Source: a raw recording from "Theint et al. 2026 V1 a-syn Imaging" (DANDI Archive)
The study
Lewy body dementias involve alpha-synuclein aggregates in cortical neurons and impaired visual perception. The authors inject primary visual cortex (V1) of Thy1-jRGECO1a mice with alpha-synuclein pre-formed fibrils, which seed aggregates, or a control solution, and image the awake mice through a cranial window over the following months, with or without visual stimuli.

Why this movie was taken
It is one of many recordings collected to measure neuronal activity over time, not chosen for its content, so it may be uneventful. Awake head-fixed mouse 323, upper layers of V1, 5 months after injection, in front of a black screen; the file does not say which injection it received. Two-photon imaging of jRGECO1a, a red calcium indicator that brightens when neurons and their processes fire; aggregates are not reported. Left: fluorescence, fixed contrast. Right: same field, dF/F against each pixel's 30th percentile in this clip, black 0% to white +75%; faint flickering grain is photon noise. It is a 59.6 s excerpt of a longer recording: 150 frames, 0.4 s apart, each averaging four raw frames (10 Hz). Frames were rigidly aligned; motion in depth remains and bleaching is uncorrected. Pixels 1.1 µm; each panel about 0.4 mm wide. The picture may be rotated or mirrored.

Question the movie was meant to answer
What spontaneous activity do V1 neurons show without visual stimulation at this time after injection: which cells change, when, and are changes isolated or shared?

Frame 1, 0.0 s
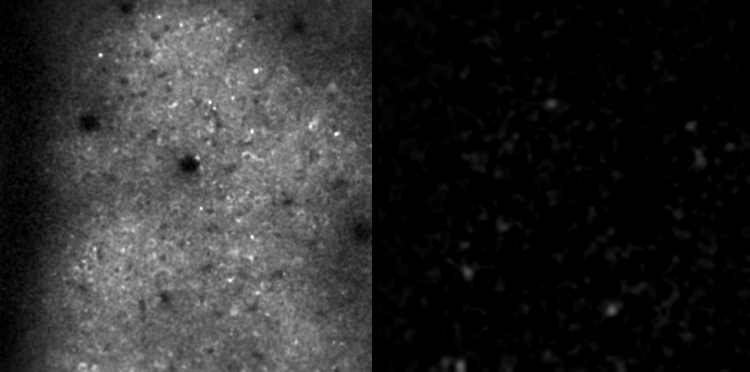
Layer 2/3-type pyramidal neurons of V1 and the dendrites and axons around them carry jRGECO1a here. When a neuron fires, calcium enters through voltage-gated channels and brightens the indicator within tens of milliseconds; the signal then falls by half in roughly 0.1 to 0.2 s in Thy1 lines (PMC6181368) as calcium is cleared, so a 0.4 s frame can blend several spikes and a cell that stays bright for several frames is probably still firing. The diffuse glow is mostly neuropil. The larger round dark gaps are probably vessels cut across, since blood lacks the indicator, while smaller ones may be weakly labelled cell bodies. The scattered bright puncta barely appear in dF/F, so they are not active now; they may be unresponsive indicator stored in lysosomes, as reported for jRGECO1a (PMC4846379), or processes in cross-section.

With only a black screen, activity should come from recurrent cortical input, thalamic drive and the animal's arousal or movement. Seeded alpha-synuclein could alter that balance, but neither aggregates nor this mouse's injection is known.

The network is now largely quiet: most of the neuropil sits near its baseline. A few separate spots, including one roughly 15 µm across in the close-up, are modestly raised, as expected if single cell bodies had fired recently. Nothing shows a shared event, though one frame cannot reveal timing.

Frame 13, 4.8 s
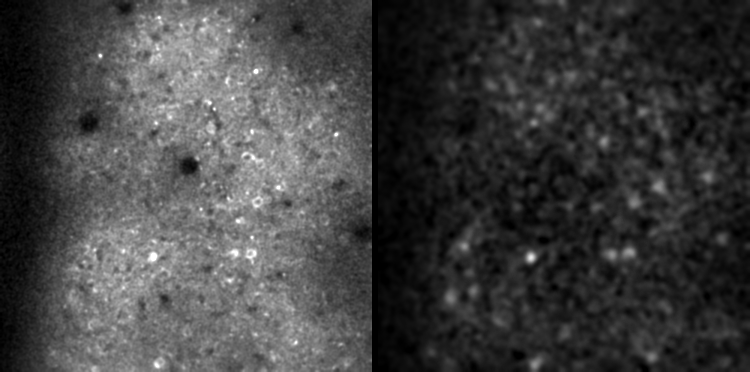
The local network passes through one brief shared event and a deep quiet, then enters a second, stronger one. At 0.8 s one soma fires strongly. By 1.2 s the neuropil is raised broadly and about ten somata are active together: the 0.8 s cell is still raised, two neighbouring cells join, and another soma is brightest. At 1.6 s the neuropil is back at baseline; the brightest cell and, more weakly, the neighbouring pair are fading, as expected when calcium clears after short spike bursts. The neuropil rises slightly at 3.2 s, then is almost silent at 4.0 s.

The second event begins at 4.4 s, when the 0.8 s cell saturates the dF/F display. By 4.8 s, roughly a dozen somata and much of the neuropil are raised together. Several active cells form bright rings, because calcium-bound indicator fills the cytoplasm around a dimmer nucleus. The 0.8 s cell, already declining, and the 1.2 s pair are active again, so some cells recur across events, while the brightest 1.2 s cell is not clearly involved.

The neuropil rise probably sums calcium in many axons and dendrites under common recurrent or arousal-linked drive. Depth motion could contribute, though the vessel gaps and stable puncta look unchanged.

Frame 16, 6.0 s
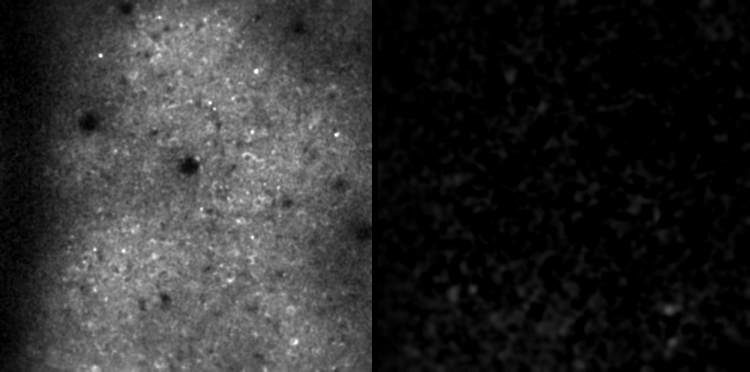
The shared event breaks into two brief waves with partly different members, then the network falls almost silent. By 5.2 s most of the neurons active at 4.8 s have faded, including the side-by-side pair, while one modestly raised cell becomes the brightest in the field. It probably fired a further burst and declines over the next two frames.

At 5.6 s the neuropil rises again, mostly in one half of the field. A group of cells not prominent before joins in, along with two neighbouring cells already active at 4.8 s and a third beside them that was only weakly raised at 5.2 s. Recurrent input probably re-engages some cells while recruiting others.

By 6.0 s nearly all somata and neuropil are at or below baseline, with a couple of weak cells left. A loss this fast fits few spikes per cell and prompt calcium clearance after common drive ends, though a small depth shift could exaggerate it; the vessel gaps look unchanged.

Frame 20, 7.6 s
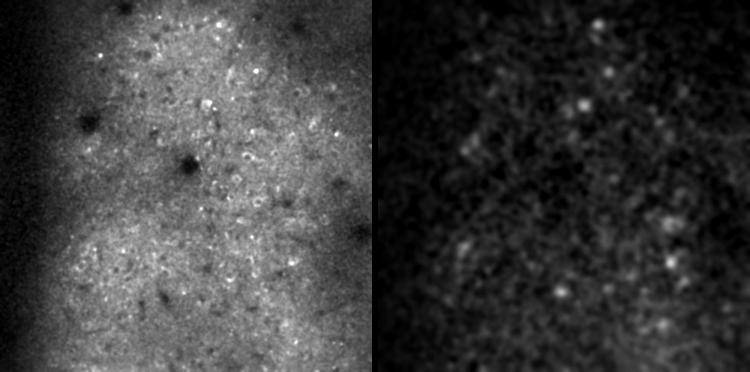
The network leaves its brief silence in steps, with the neuropil rising before many cell bodies join in. At 6.4 s most of the tissue is still at baseline. By 6.8 s the neuropil is modestly raised across much of the field, but only a few somata stand out, including a close pair at the field's edge that has faded by 7.2 s. Other cells brighten at 7.2 s, and at least two of these stay active at 7.6 s, when about ten somata scattered through the field are raised together.

This order would fit shared input, or firing in cells outside this plane, filling local axons and dendrites with calcium before more neurons here reach spike threshold, though at 0.4 s per frame it does not prove cause. Some smaller dark gaps look softer at 7.6 s than at 6.0 s, so slight depth motion may add to the diffuse rise, but it would not easily explain cells switching on at different times.

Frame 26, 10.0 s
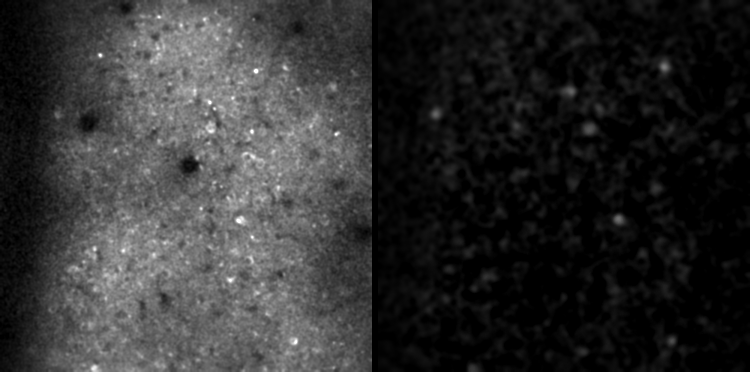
The shared event that was building at 7.6 s peaks at 8.0 s, then gives way to isolated firing. At the peak the neuropil is raised almost everywhere. One soma already active brightens further, and several others light up strongly for the first time in this event, one as a clear ring. Membership then turns over: by 8.4 s the ring cell and the earlier soma have faded, while other cells rise and the neuropil is already falling. This fits common drive in which each neuron spikes only briefly.

By 8.8 s the neuropil is near baseline, yet one soma newly becomes the brightest in the field. It fades by 9.6 s, while a neighbour about 35 µm away appears at 9.2 s and stays weakly raised to 10.0 s, probably through repeated spikes or slow calcium clearance. A cell near the dim margin is also raised intermittently, and a few scattered somata are weakly active at 10.0 s. Individual neurons therefore still fire after shared drive subsides; the steady vessel gaps argue against a large depth shift.

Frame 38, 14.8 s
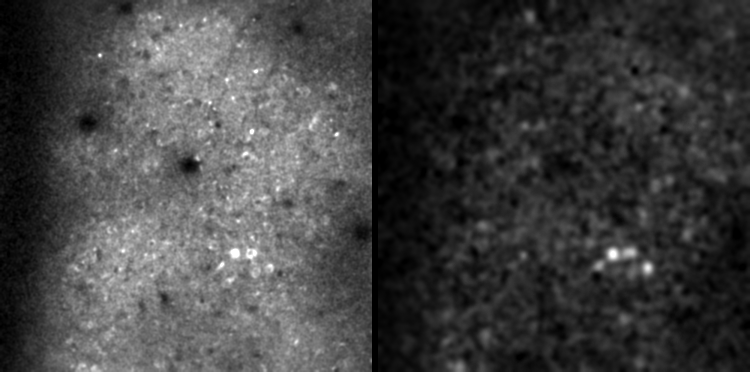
The network fires in scattered cells and then in turn within one small neighbourhood, before a broad shared event takes over. At 10.4 s the neuropil rises briefly and two somata fire strongly; at 10.8 s a cell near the field's edge and another about 100 µm away lead, and both have faded by 11.6 s. A group spanning about 50 µm now takes turns: one member is bright at 11.2 to 11.6 s, a second is brightest at 12.4 s and a third at 13.2 s, when most neuropil is near baseline, so strong bursts do not require field-wide drive.

From 14.0 s the neuropil climbs across the whole field. At 14.4 s the brightest somata lie outside the group; at 14.8 s, when the diffuse rise nearly matches that of 8.0 s, the third cell fires again with a ring-shaped neighbour, the first member and a weaker cell beside them, while the second is barely raised.

Shared local input or mutual excitation could explain the turn-taking, though a few turns could be chance, and the final coincidence lies inside a field-wide event. Stable puncta dim by roughly a tenth at 14.0 to 14.4 s and small gaps soften, so slight depth motion probably contributes to the diffuse rise.

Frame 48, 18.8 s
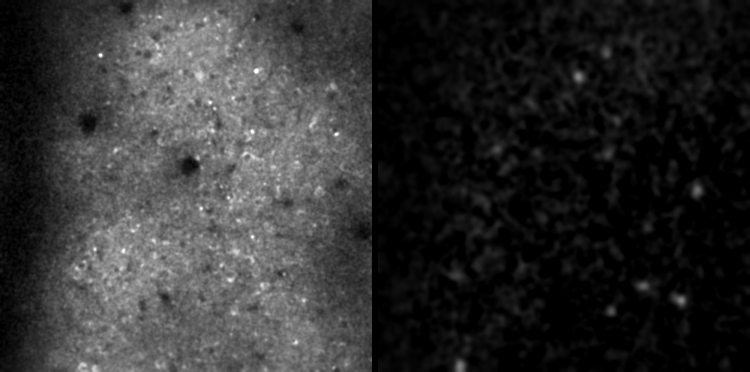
As the 14.8 s group fades, one distant neuron takes over and fires for more than two seconds, and a brief field-wide rise follows. Already raised at 15.2 s, this neuron saturates the dF/F display from 15.6 to 16.4 s, dips at 16.8 s, saturates again at 17.2 and 17.6 s, and fades by 18.8 s. The indicator's fast decay means that such a plateau requires continued spikes, with a short pause. At 16.0 s about fifteen other cells are active, including several group members, over neuropil that stays modestly raised throughout.

At 16.4 and 16.8 s the brightest cell of the 14.8 s group fires again with the previously weaker cell about 20 µm away, which strengthens the case for input shared by that pair. A cell about 60 µm from the distant neuron becomes very bright at 17.2 and 17.6 s.

At 18.4 s the neuropil jumps across nearly the whole field although only a few somata are strongly active, among them that last cell. Many of the contributing axons and dendrites may therefore belong to neurons outside this plane. By 18.8 s only a few weak cells remain above neuropil close to baseline; the vessel gaps persist, giving no sign of a large depth shift.

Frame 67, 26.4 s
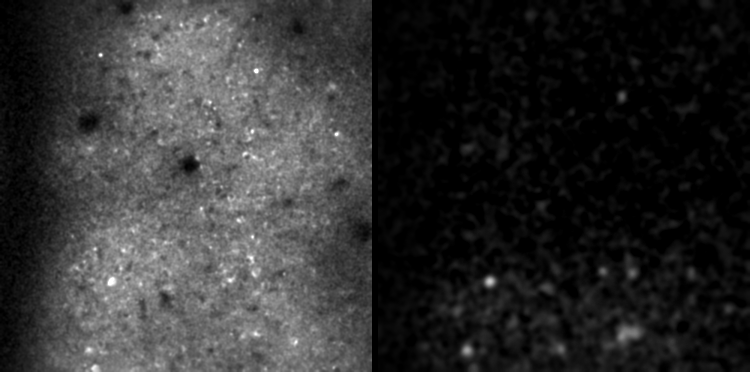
The network passes through its longest quiet stretch so far, then shows two bursts weighted toward the same part of the field. At 20.0 s only a few scattered somata are raised, and by 21.2 s nearly every cell and the neuropil sit at or below baseline. Spiking and synaptic input are probably low across the area, since the vessel gaps and puncta look unchanged.

The quiet ends at 22.8 s. By 23.2 s neuropil rises across the field, about twice as much in one half, and about fifteen somata are active; one of them saturates dF/F, with a neighbour about 23 µm away also strong. Both stay bright at 23.6 s over neuropil that has already fallen, so they probably spike longer than most.

At 25.2 s two cells about 40 µm apart brighten together, as they did at 18.8 and 20.0 s, so they may share input. The regional burst then returns: the 23.2 s neighbours are raised at 25.6 s, and at 26.0 s the stronger saturates while neuropil in its part of the field rises about three times as much as elsewhere. By 26.4 s that soma and a side-by-side pair remain active within the shrinking patch. Recurrence in the same region fits regional drive better than depth motion during scanning.

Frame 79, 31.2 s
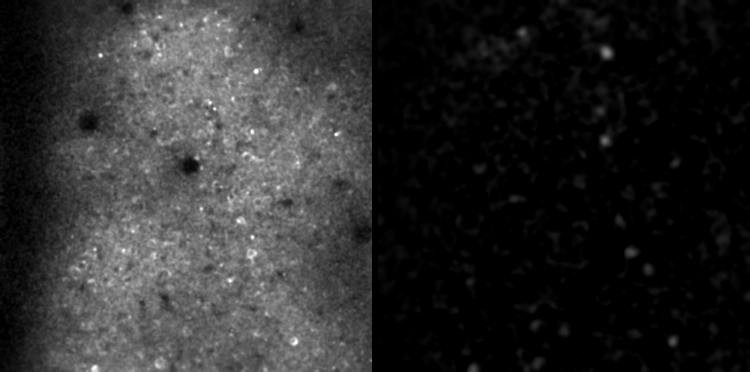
The regional burst gives way to small, changing sets of neurons, broken by a near-total silence and then a brief shared event. By 27.2 s the strongest soma has faded while weak neuropil signal spreads; at 27.6 s neuropil rises over most of the field with few active somata, chiefly two about 30 µm apart. One of them is still strong at 28.0 s, when a second cell far away is raised, and by 28.8 s others have replaced both.

At 29.2 and 29.6 s nearly all neuropil falls below baseline, yet at 29.6 s one soma, probably a member of the 26.4 s side-by-side pair, fires, and it strengthens at 30.0 s. Its spiking evidently does not need strong local drive. Vessel gaps and puncta look unchanged, arguing against a large depth shift.

Half a dozen somata are active at 30.4 s, and at 30.8 s more than ten fire together as the neuropil rises. By 31.2 s the neuropil has dropped, and the two brightest cells are fading participants of 30.8 s. Three neurons within about 25 µm recur: one at 28.0, 30.4, 30.8 and 31.2 s, another at 28.8 and weakly at 30.4 s, a third at 30.4 and 30.8 s. They may share local input, though their timing only partly overlaps.

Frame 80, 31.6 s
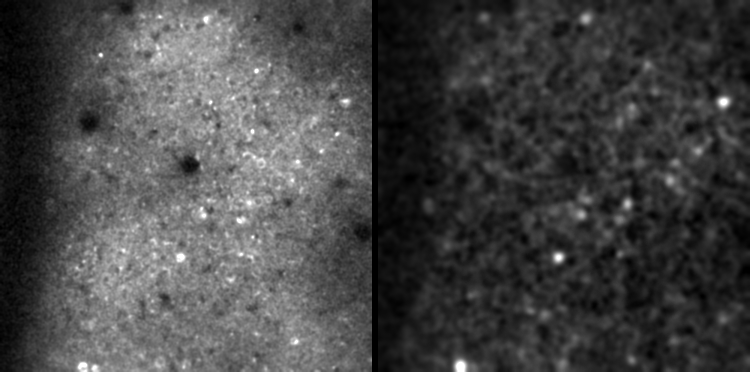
The network switches abruptly from sparse firing to a broad shared event, 0.8 s after the smaller one of 30.8 s. Within one 0.4 s frame the neuropil rises across nearly the whole field, and three somata roughly 160 to 410 µm apart fire strongly, one of them a clear ring. About ten others, clustered mostly in one half of the field, rise more weakly. The two brightest cells of 31.2 s have already faded, so this event recruits a largely new set. The strong ring-shaped cell lies directly beside one that was weakly active at 31.2 s and is no longer prominent, so even touching neighbours fire at different moments.

Unlike the 6.8 to 8.0 s event, neuropil and somata rise together at this frame rate, as expected from sudden common input, perhaps linked to arousal or movement. However, several stable puncta dim and small gaps soften, so brief depth motion probably inflates the diffuse rise and some weak spots. It less easily explains the three strong cells, which most likely fired bursts.

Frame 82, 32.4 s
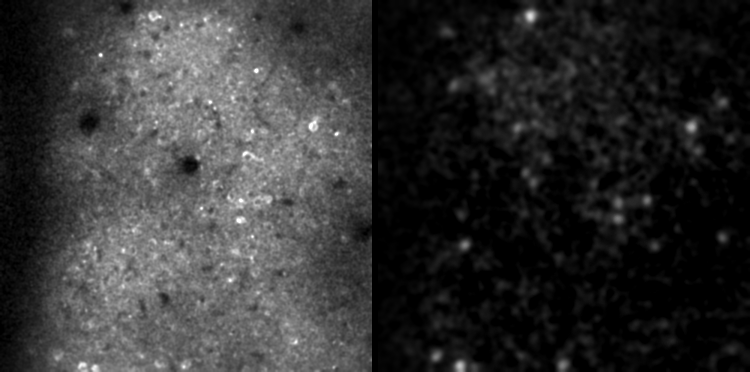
The shared event breaks up quickly, and its members drop out at different rates while new neurons take over. By 32.0 s the neuropil has fallen, first in one half of the field, and one of the three strong cells is nearly back to baseline. The other two still shine; by 32.4 s one is weak and the ring-shaped one is only moderately raised. They probably fired longer or later within the event.

At 32.4 s a soma about 45 µm from the fading edge cell switches on as a clear ring, while another far away, faint at 32.0 s, becomes strong. Three cells within about 30 µm are also raised: one stays modestly active throughout, a second strengthens, and the third appears beside a cell that was brighter at 31.6 s. Local drive therefore probably outlasts the broad event as its members change. Small gaps look sharper again, so reversal of a depth shift may exaggerate the neuropil's fall, but it explains the staggered somatic firing less well.

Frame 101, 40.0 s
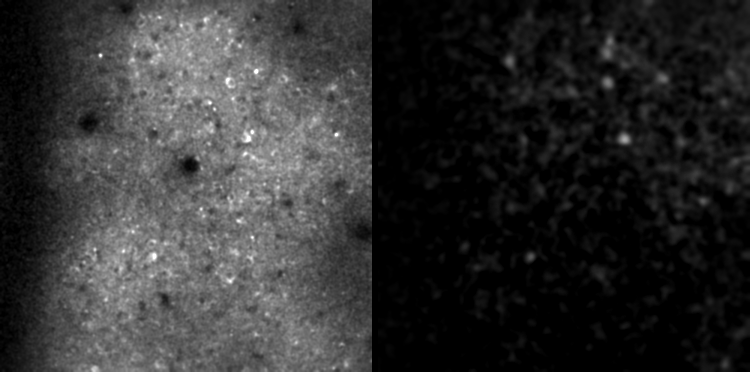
The network falls silent for one frame, then fires richly over quiet neuropil before a few neurons sustain activity together. Many small somata remain active at 32.8 s; at 33.2 s almost all are quiet. Within 0.8 s about eighteen scattered somata are active at 34.0 s, as many as in any shared event so far, although the neuropil is near baseline. Numerous neurons can therefore spike in the same 0.4 s without a strong diffuse rise, perhaps because their outputs are sparse here.

Activity thins by 34.8 s. At 36.0 s a soma already raised at 33.6 s becomes the brightest, so it has burst again, and another far away fires strongly. From 36.4 to 37.2 s the neuropil stays modestly raised with about a dozen somata, a weaker but longer shared phase. The second cell then builds to a peak near 38.4 s, while a neighbour about 40 µm away joins at 37.6 s and stays bright until 39.6 s; both are much weaker by 40.0 s, as is a ring-shaped cell close by that peaked at 39.6 s. Overlapping, repeated firing in these cells amid weak neuropil fits local drive.

Elsewhere two cells about 30 µm apart alternate: one at 37.6 and 40.0 s, the other at 38.8 s. Stable puncta keep their brightness, so depth motion is an unlikely cause.

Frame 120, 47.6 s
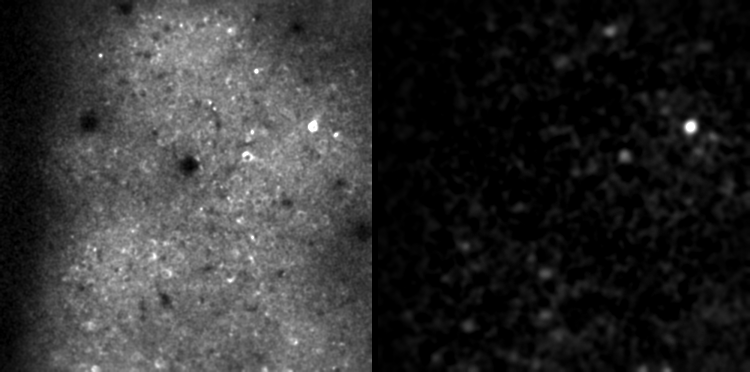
The network passes through a near-silence and a shared event, while one neuron bursts repeatedly. At 41.2 s two cells about 25 µm apart fire together, the brighter strongly, and several distant somata are raised. Almost everything is quiet by 42.0 s. At 42.4 s two other somata about 100 µm apart lead over weak neuropil; one is still bright at 42.8 s, and activity is low again by 44.0 s.

At 44.8 s the neuropil rises broadly with about ten somata, and one pear-shaped neuron, modestly raised around 43 s, saturates the dF/F display. At 45.2 s the neuropil is back at baseline, yet this neuron and several others, including two from 40.0 s about 60 µm apart, remain active. The neuron saturates again at 46.0 s, dims sharply by 46.8 s, rebounds at 47.2 s and saturates once more at 47.6 s. These separate peaks require repeated spike bursts.

Its position and outline, with a short process that is probably a proximal dendrite, match the neuron that dominated 15.6 to 17.6 s, so it is a repeatedly active member of the population. Only some of its bursts coincide with neuropil rises, which suggests selective input or intrinsic bursting. The vessel gaps stay put, so depth motion is an unlikely cause.

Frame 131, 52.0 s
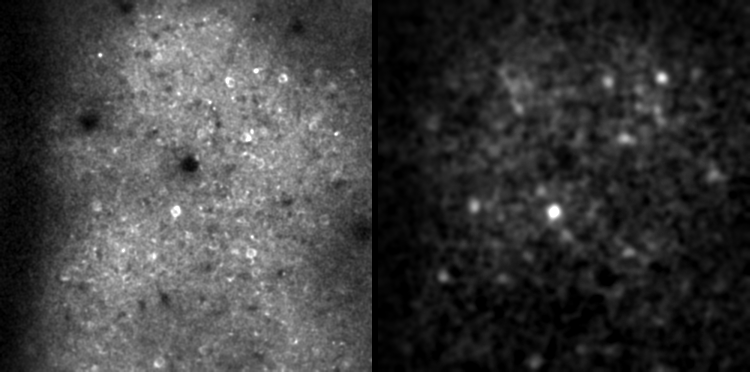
The network fires as small, changing sets of cells over mostly quiet neuropil, then enters another broad shared event. The 47.6 s neuron has faded by 48.4 s, when one near the field's edge takes over. It fires again strongly at 50.4 s after staying silent from 48.8 to 50.0 s, which adds another separate burst to its series. Two cells about 35 µm apart, weak together at 48.4 s, are also active at 50.4 s, one strongly, suggesting shared input. A more distant cell stays raised from 48.4 to 50.4 s, probably through repeated spikes, and at 50.0 s neuropil in its part of the field rises briefly.

At 51.2 s one soma remains prominent, and at 51.6 s another fires strongly. By 52.0 s neuropil rises over much of the field, and a ring-shaped cell that was quiet just before saturates the dF/F display. Another strong cell lies directly beside the one active at 49.6 s, while the 47.6 s cell is not recruited. Common drive probably engages a largely new set. Small gaps soften, which could reflect slight depth motion or glow from active tissue above and below the plane.

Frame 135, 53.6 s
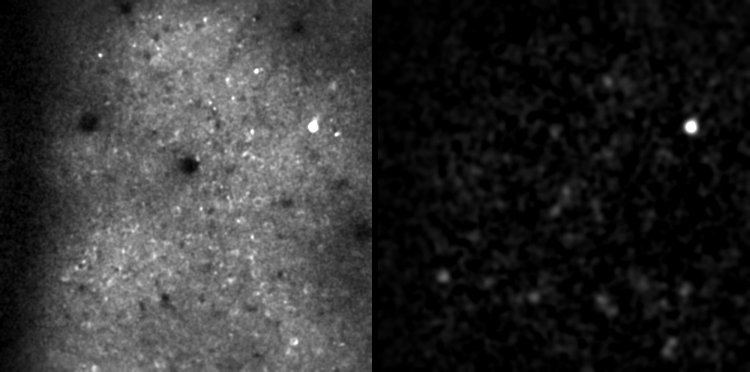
The shared event fades over a few frames, and the network passes from one strongly firing neuron to another that fires almost alone. By 52.4 s most recruited somata have faded and the neuropil is about halved; it stays modestly raised at 52.8 s before sinking. The ring-shaped cell saturates dF/F at 52.4 s, remains near saturation at 52.8 s and drops sharply by 53.2 s. Given the indicator's fast decay, it probably kept spiking until about 52.8 s.

At 52.8 s a neuron roughly 175 µm away, faint one frame earlier, saturates the display in one step and stays there to 53.6 s while neuropil falls close to baseline. It is the same pear-shaped neuron that burst at 44.8 to 47.6 and 50.4 s. Its bright, filled soma and short attached process, probably a proximal dendrite, fit sustained spiking, though saturation hides whether calcium is still rising. Vessel gaps and puncta look steady, making depth motion an unlikely cause. A few scattered cells are active alongside it, but strong local drive is not evident.

Two 52.0 s participants reappear, one clearly at 53.2 s and another weakly at 53.6 s, probably from new spikes.

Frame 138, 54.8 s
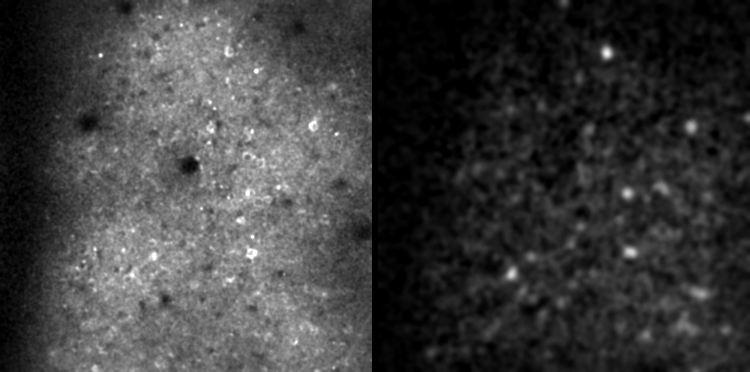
The lone burst winds down, and the network rebuilds a shared event through a few changing cell bodies. The dominant neuron still saturates dF/F at 54.0 s, then declines over two frames to a moderate ring. A fall this slow probably means spiking tapers rather than stops, and the dimmer nucleus becomes visible again as cytoplasmic signal drops.

Meanwhile, three cells lead the wider activity at 54.0 s, two of them about 30 µm apart. One of that pair is the ring-shaped cell that saturated at 52.0 s, so it has fired anew; it stays active at 54.4 s as several others join over weak neuropil. By 54.8 s it is quiet, and neuropil rises broadly: one soma already raised at 54.4 s strengthens, while others switch on, including one far away near the field's edge. Unlike the 6.8 s onset, several somata here precede the broad neuropil rise, so early firing may help recruit the network, though common input could drive both. Stable puncta and vessel gaps hold their brightness and contrast at 54.8 s, so depth motion is not an obvious cause of the diffuse rise.

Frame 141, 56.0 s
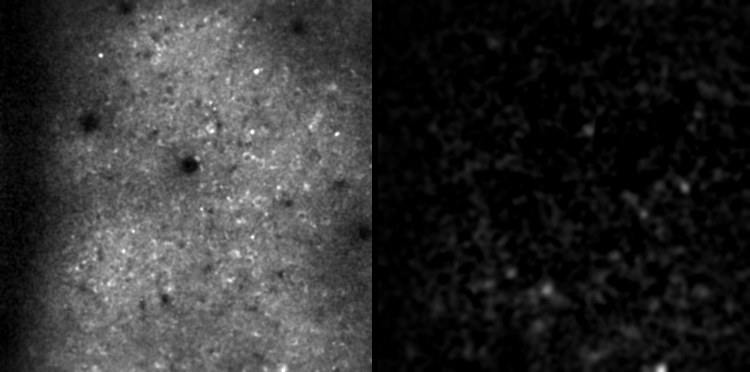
The shared event outlasts its first members, then collapses within one frame. Two somata about 200 µm apart stay active from 54.8 to 55.6 s, so they probably spike repeatedly, while most other leading cells of 54.8 s fade by 55.2 s or soon after. New cells take their place: one near the dim margin is bright only at 55.2 s, and at 55.6 s a weakly raised soma saturates the dF/F display as another strengthens. Common drive therefore probably continues for about a second while its strongest responders change.

By 56.0 s neuropil and nearly all these somata are near or below baseline, and one cell at the field's edge fires strongly. The saturated neuron loses most of its signal in one frame, which this indicator's fast decay allows once spiking stops. Stable puncta are dimmer at 55.6 s and recover at 56.0 s, so a slight depth shift probably distorts the end of the event, although the large vessel gaps stay put.

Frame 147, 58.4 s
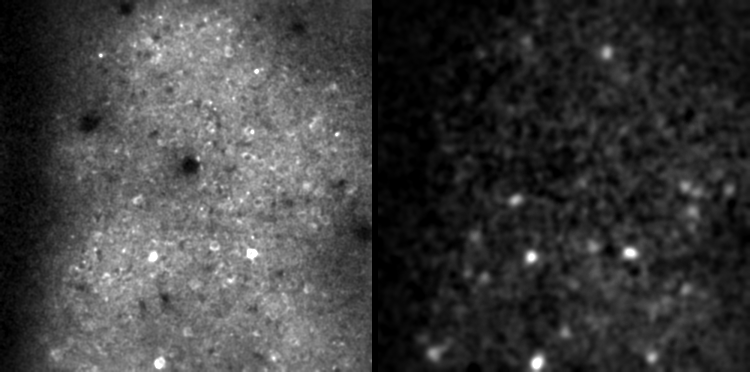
The network restarts locally, falls nearly silent, then enters another shared event. At 56.4 s four neurons within about 60 µm become active over modestly raised neuropil, with a few strong cells elsewhere. By 56.8 s three of the four have faded to weak or moderate signals, while the other, weaker before, becomes the brightest of the group. It is faint at 57.2 s, when almost everything is quiet, then rebounds at 57.6 s with a more distant cell. The rebound requires new spikes, and the turn-taking again fits shared local input.

At 58.0 s the neuropil rises modestly across the field while somata stay faint. By 58.4 s three cells about 110 to 155 µm apart saturate the dF/F display and about ten others are raised more weakly. As at 6.8 s, neuropil leads the strong somata, which fits common input building before bursts. Small gaps soften slightly while stable puncta hold their brightness, so any depth motion is probably slight, and the three brightly filled somata most likely reflect intense firing.

